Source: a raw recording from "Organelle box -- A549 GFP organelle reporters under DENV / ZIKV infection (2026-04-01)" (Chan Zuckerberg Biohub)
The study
Live A549 human lung adenocarcinoma cells, each well carrying one GFP-tagged organelle marker (SEC61B, TOMM20, EEA1 or CLTA), were filmed uninfected or after Dengue or Zika virus was added, with two replicate wells per condition.

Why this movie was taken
It is one of 17 Zika fields with the EEA1 marker (wells C5 and C6); this one is from well C5. It belongs to a systematic collection and was not chosen for what it shows. Left panel: GFP-tagged EEA1, marking early endosomes, as a maximum projection that may not span the whole cell depth, shown with gamma 0.7 and fixed contrast; the brightest parts can saturate. Right panel: label-free phase of the same field, one plane, reconstructed from brightfield. Spinning-disk confocal, 0.352 µm per pixel. There are only four frames, at 0, 6, 12 and 18 h after the first; filming began a few hours after virus was added, dose not given. No channel shows which cells are infected. Cells can move, divide or detach unseen between frames. Bleaching, drift and focus are uncorrected, and fields of one well may overlap.

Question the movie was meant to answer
Do the early endosome signal and the cells' shape, number or arrangement change over 18 h in a well given Zika virus, and if so how, compared with uninfected and Dengue wells?

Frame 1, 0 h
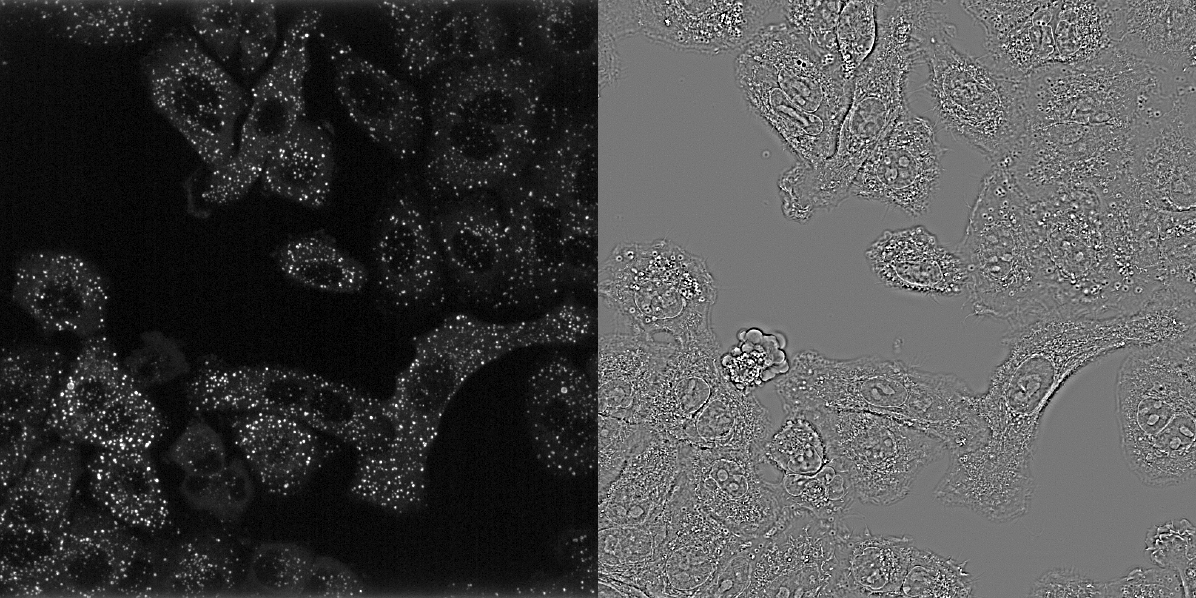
These A549 lung epithelial cells sort what they take up through early endosomes. EEA1 is recruited from the cytosol to these membranes by Rab5-GTP and the lipid PI3P, and there it tethers vesicles so they can fuse. Spots therefore report membrane-bound EEA1, and haze mostly the cytosolic pool. In other work, Zika virus enters by clathrin-mediated endocytosis, passes through early endosomes and fuses in acidified late endosomes within minutes [PMC6500006], then replicates on ER membranes. Filming began hours after virus was added, so much of the first entry has probably already happened. The test is whether infection later alters endosomes, cell shape or survival.

At this point most cells look healthy and well spread. They form flat islands around open substrate, with clear nuclei and nucleoli, and one cell stretches between neighbours along a smooth concave edge that suggests tension. Most cells hold many separate EEA1 puncta throughout the cytoplasm. Two isolated vesicles, 2-3 µm across and in different cells, carry EEA1 around their rims, so they are probably enlarged endosomes or young macropinosomes. Some cells, including the one above the left island, are already crowded with small round bodies, perhaps vacuoles or lipid droplets. Brightness varies between cells, probably through uneven tag expression.

One rounded cell beside the left island is covered in blebs and has only faint, diffuse EEA1, as expected of a dying cell. Just below it, compact cells also have weak EEA1, but they keep visible nuclei and no blebs, so they may be rounding for division or respreading after it. The death cannot be blamed on Zika, since cultures always lose some cells and infection is unmarked.

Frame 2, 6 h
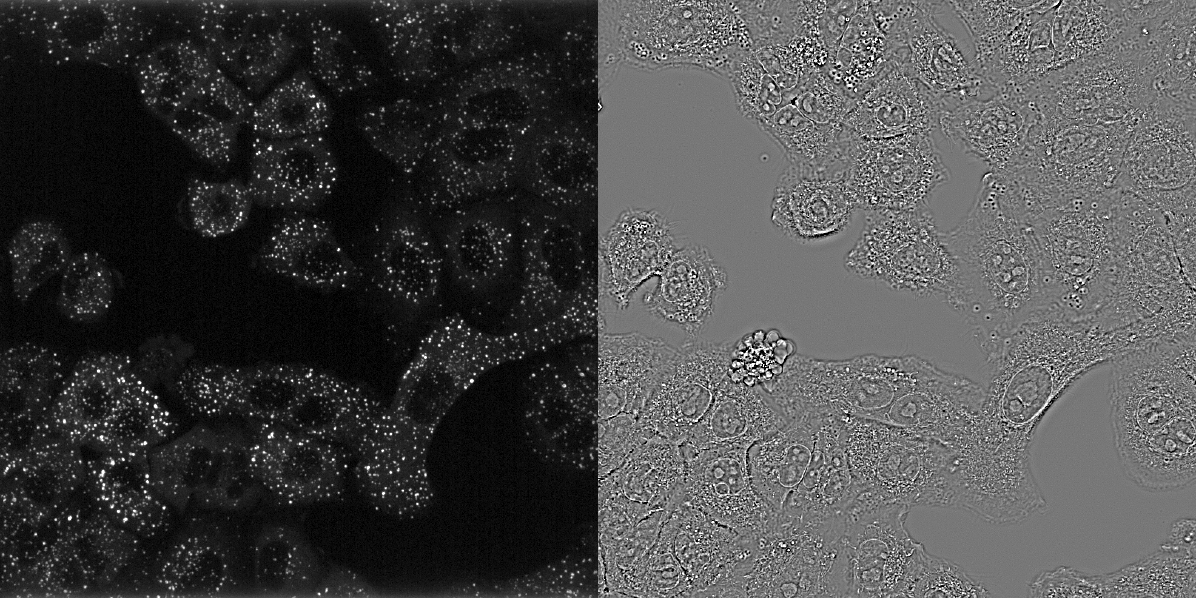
The monolayer is still behaving like a growing, motile epithelium, covering about 80% of the field against 75% at 0 h, and early endosomes show no collective change. The cell above the left island has been replaced by two smaller ones, each with dispersed EEA1 puncta and touching the island below through little more than a thin process. This is probably a division, although migration could have brought one in. In the upper cluster, the bordering cell with two closely packed nuclei at 0 h has given way to four smaller nuclei, which points to mitosis there, though whether the cytoplasm also divided is unclear. Beside it, two nucleated cells have become three: a compact cell with a clear nucleus sits where an elongated cell's tail had reached. It may be a daughter that has not fully spread or the elongated cell pulled in; its visible nucleus argues against mitotic rounding. The lone central cell has spread and met the right island.

The compact cells beside the dying cell have flattened, with clear nuclei and still weak EEA1, so they were probably respreading after division. The blebbed cell remains a cluster of vesicles with faint EEA1.

Crowded round bodies are now more conspicuous in the upper cluster. Zika can cause vacuolation, but similar granular cells also occur in uninfected wells, so nothing here ties these to infection.

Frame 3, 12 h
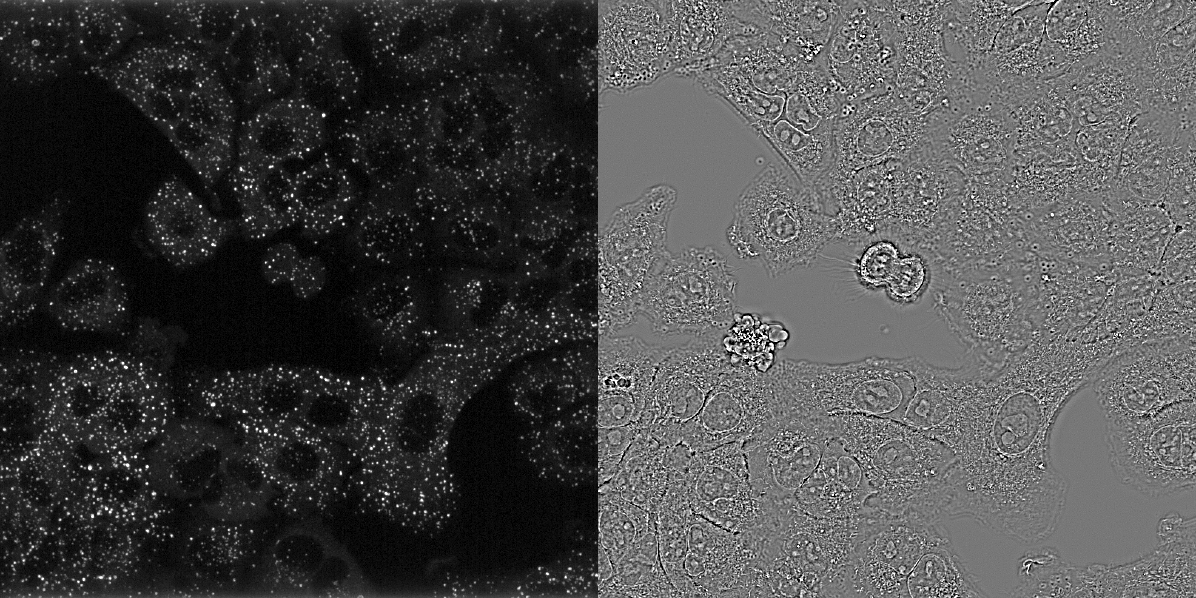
The cells are still dividing and migrating, with no sign of widespread virus-induced damage; they now cover about 88% of the field. In the central gap, a cell is finishing cytokinesis: two rounded, equal halves meet at a narrow waist, while thin retraction fibres still tether one half to the substrate. The flat edge cell seen here at 6 h was probably the mother. EEA1 puncta are present in both halves, so each daughter inherits early endosomes. The puncta look fewer than in spread neighbours, but rounding puts part of the cell outside the imaged depth.

The compact cell below the upper cluster has spread, still joined to the cluster by a thin strand, so its compact shape was not a step toward death. The bordering cell or cells above it still hold four packed nuclei, and their free edge is now straight, as if under tension. The right-hand cells have spread into a nearly continuous sheet. The upper cluster's round bodies are less conspicuous, which weakens the case for progressive vacuolation. A tight group of coarse dark granules has appeared beside a nucleus in the left island, where none was seen at 6 h; it could be engulfed debris or large lysosomes, and it has no matching EEA1 signal.

EEA1 remains dispersed, without collective clustering or loss, apart from one isolated rim-labelled vesicle about 3 µm across at the upper edge. The corpse remains nearly unlabelled, and the cells below it stay weak. Uninfected or slowly infected cells could explain this.

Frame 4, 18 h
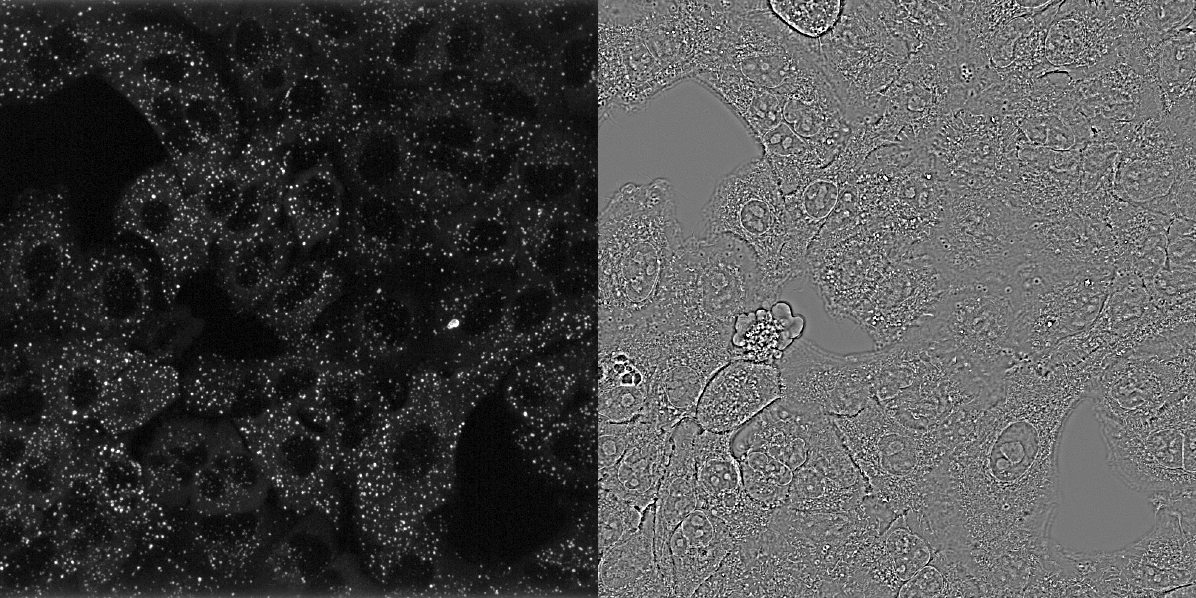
The epithelium is closing its gaps by division, spreading and migration, reaching about 94% cover, still without widespread cytopathic damage. The dividing pair is gone from the central gap, and flat, nucleated cells with dispersed EEA1 puncta now occupy that side. They are probably the respread daughters, perhaps joined by migrating neighbours. The left island has met the upper cluster, splitting the former gap into a small central opening and a larger one toward the upper-left border; the lower-right gap has also narrowed.

Beside the persistent corpse, one of two closely apposed nucleated regions seen at 12 h has become compact and sharply bounded. Its EEA1 haze and puncta extend across its middle with little nuclear shadow, which fits rounding for mitosis, though early detachment is possible. Another cell at the upper edge has also rounded.

The brightest puncta are about a sixth dimmer than at 0 h but remain scattered. Uninfected fields dim by about 8-16% over the same time, so bleaching, focus or flatter cells could explain this without infection. One EEA1-channel body in the right sheet, about 4.5 by 2.8 µm, saturates in places around a less bright part and coincides with a dense granule; it could be an enlarged endosome, an aggregate or debris. This field therefore shows no clear collective endosomal response, but cannot exclude infection: in other work, Zika-infected A549 layers begin rounding only about 24 h after infection [PMC9431523], close to or beyond the end of this film.

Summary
A549 cells sort internalised cargo through early endosomes, where Rab5-GTP and the lipid PI3P recruit EEA1 to tether vesicles for fusion. Zika virus passes through this compartment to fuse in late endosomes within minutes [PMC6500006], before replication on ER membranes, but filming began after much of the first entry had probably passed. At 0 h, most cells were flat and nucleated with scattered EEA1 puncta; one blebbed, dying cell had only faint EEA1. By 6 h, two smaller cells replaced one above the left island, two nuclei had become four in the upper cluster's border cell, and compact weak-EEA1 cells had flattened. At 12 h, a cell in the central gap was finishing cytokinesis, with endosomes in both halves. By 18 h, flat cells occupied that site, the left island had met the upper cluster and the gaps had narrowed. Two rounded cells were then present, at least one possibly mitotic. Puncta stayed dispersed but were somewhat dimmer, and one very bright body appeared.

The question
The movie answers partly. Cell arrangement clearly changed: cover rose from about 75% to 80, 88 and 94% through spreading, migration and division. Cell number probably rose, but cells crossing the field's edges prevent a firm count. Shape changes were local, such as compact cells flattening by 6 h and 12 h. EEA1 showed no collective clustering, enlargement or loss: detected puncta went from about 67 to 77 per 1000 µm² of cell, and the brightest dimmed by about a sixth.

Two uninfected fields behaved much the same: cover rose from 73 to 99% and 67 to 95%, puncta density from 70 to 87 and 71 to 75, with 8-16% dimming. One Dengue field went from 74 to 95% cover with steady puncta. The three Zika fields examined, two from this well and one from the other, closed a slightly smaller share of their open area than the uninfected pair, but started with different gaps and are too few to call this an effect. Infected A549 layers in other work begin rounding at about 24 h [PMC9431523], so little visible damage is expected this early. Nothing can be assigned to Zika without an infection marker, and effects in a minority of cells could be missed.

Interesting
1. A small group below the corpse keeps weak EEA1 at all four times, its brightest puncta less than half as bright as those of the left island. These cells may be a lineage inheriting low tag expression, or cells with less membrane-bound EEA1. I am moderately confident they are related. Frequent imaging for tracking, with antibody staining for total EEA1 and Rab5, would separate these.

2. A dense granule cluster without matching EEA1 appears within or on a left-island cell at 12 h and is larger at 18 h. It could be engulfed apoptotic debris, autolysosomes or vacuoles; confidence in any one is low. Z-stacks with LysoTracker, LAMP1 and viral envelope staining would test this.

3. Isolated vesicles 2-3 µm across carry EEA1 around their rims at 0 h and 12 h, in separate cells. They may be macropinosomes or enlarged endosomes; the rims are clear, the origin a guess, and their frequency without virus was not established. Fluid-phase dextran uptake with Rab5 staining, in infected and uninfected wells, would test this.

